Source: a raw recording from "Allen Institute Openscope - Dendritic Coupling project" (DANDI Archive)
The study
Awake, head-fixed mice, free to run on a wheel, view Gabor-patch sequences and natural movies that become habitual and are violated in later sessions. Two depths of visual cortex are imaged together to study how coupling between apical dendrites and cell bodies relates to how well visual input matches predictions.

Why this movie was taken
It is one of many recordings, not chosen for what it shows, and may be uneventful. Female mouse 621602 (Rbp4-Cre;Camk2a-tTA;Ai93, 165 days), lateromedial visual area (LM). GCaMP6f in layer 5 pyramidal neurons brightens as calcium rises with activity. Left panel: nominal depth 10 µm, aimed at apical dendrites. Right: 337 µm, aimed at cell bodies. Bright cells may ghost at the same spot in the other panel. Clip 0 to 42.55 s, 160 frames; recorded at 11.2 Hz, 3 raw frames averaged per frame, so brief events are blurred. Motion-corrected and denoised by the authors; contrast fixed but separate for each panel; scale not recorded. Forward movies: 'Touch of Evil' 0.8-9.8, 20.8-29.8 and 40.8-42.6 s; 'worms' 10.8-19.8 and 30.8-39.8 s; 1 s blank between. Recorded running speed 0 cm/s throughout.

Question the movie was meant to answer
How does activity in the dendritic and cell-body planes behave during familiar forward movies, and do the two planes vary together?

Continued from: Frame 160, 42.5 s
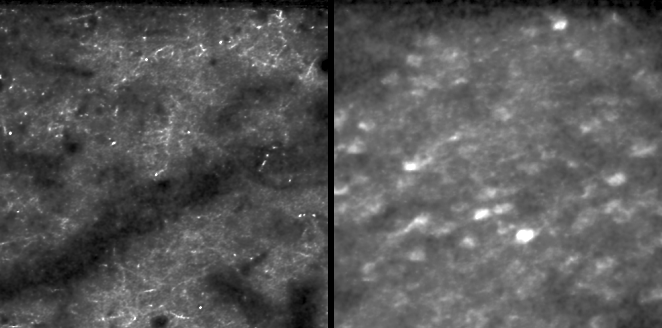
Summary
Layer 5 neurons receive much of their visual drive near the soma and much of their feedback on layer 1 tufts; spikes and dendritic calcium events can connect the two. Here, in a still mouse, deep neurons fired sparsely and in turn. An upper-left cell burst at 8.6 s and again at 10.7-11.5 s, beginning about when "worms" started or just before, and a lower-left cell rose at 9.9-10.2 s. Few cells burst from 12.6 to 16.1 s. A right-side neuron was active early in all three "Touch of Evil" showings (2.1-2.9, 21.7 and 41.5 s). An elongated neuron fired in volleys from 33.7 to 35.9 s and again at 38.0-38.3 s, and stayed raised between and afterwards.

The layer 1 mesh was mostly steady, with brief local flares at 0.8-1.1, 20.1-20.3, 27.0-27.3 and 32.1-32.4 s. Rapid rises followed by decay over about a second fit spike volleys or dendritic events, then calcium clearance; longer tails suggest continued firing.

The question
The movie answers this partly. During familiar clips, the cell-body plane shows sparse, changing bursts, while layer 1 shows rarer, local flares. The diffuse haze of the two planes rises and falls together (r = 0.94), but it does so in vessel shade too, and almost as strongly during Gabor and blank-screen recordings, so shared light or bleed between planes may account for it. Local events do not follow one another overall: the active area in layer 1 and in the deep plane is uncorrelated frame by frame (r about 0). Strong somatic bursts at 8.6, 10.7-11.5, 35.3-35.9 and 41.5-42.5 s lack a branch-wide tuft flare. This direction of mismatch is expected, since in V1 about 40% of somatic events fail to reach the distal tuft, whereas nearly all tuft events appear in the soma (PMC6974354). Tuft flares without a bright soma therefore probably have parents outside the plane. The closest matches are the uppermost upper-left soma, which led layer 1 signals by about a frame at 27.0 and 32.1 s but fired alone at 40.1 s, and the arc-shaped soma below. Tufts are not matched to somata, averaging blurs timing, and no violations are shown, so coupling within neurons and dependence on prediction remain untested.

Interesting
1. The branch cluster above the large vessel and the arc-shaped soma were raised over the same seconds (about 18-24 s; r = 0.66 across the clip, against 0.27 for the next best of 24 deep signals), far enough apart not to be ghosts. They could be one neuron or share input. Confidence is low, because this is one episode picked from many pairs, and the cluster's main flare at 20.1 s met only a weak somatic rise. A different node in the same cluster flared alone at 1.1 s, so several neurons probably intermingle there. Tracing the tufts to their somata would test it.

2. The right-side neuron became active 0.7 to 1.3 s after each "Touch of Evil" onset and not after "worms", which may mean a repeatable, content-specific response. Confidence is moderate to low: the site matches but its outline differs in the first showing, delays vary, and it also fired in the preceding blank. Registered traces across many showings, compared with shuffled onset times, would test it.

3. The elongated neuron's tapering process brightened strongly with the soma at 35.6 s but only weakly at 38.0 s, although the soma rose almost as high. Spikes may invade the dendrite to a variable degree, yet weaken before the tuft. Confidence is moderate for the difference, low for the cause. Faster imaging along one reconstructed neuron from soma to tuft would test it.

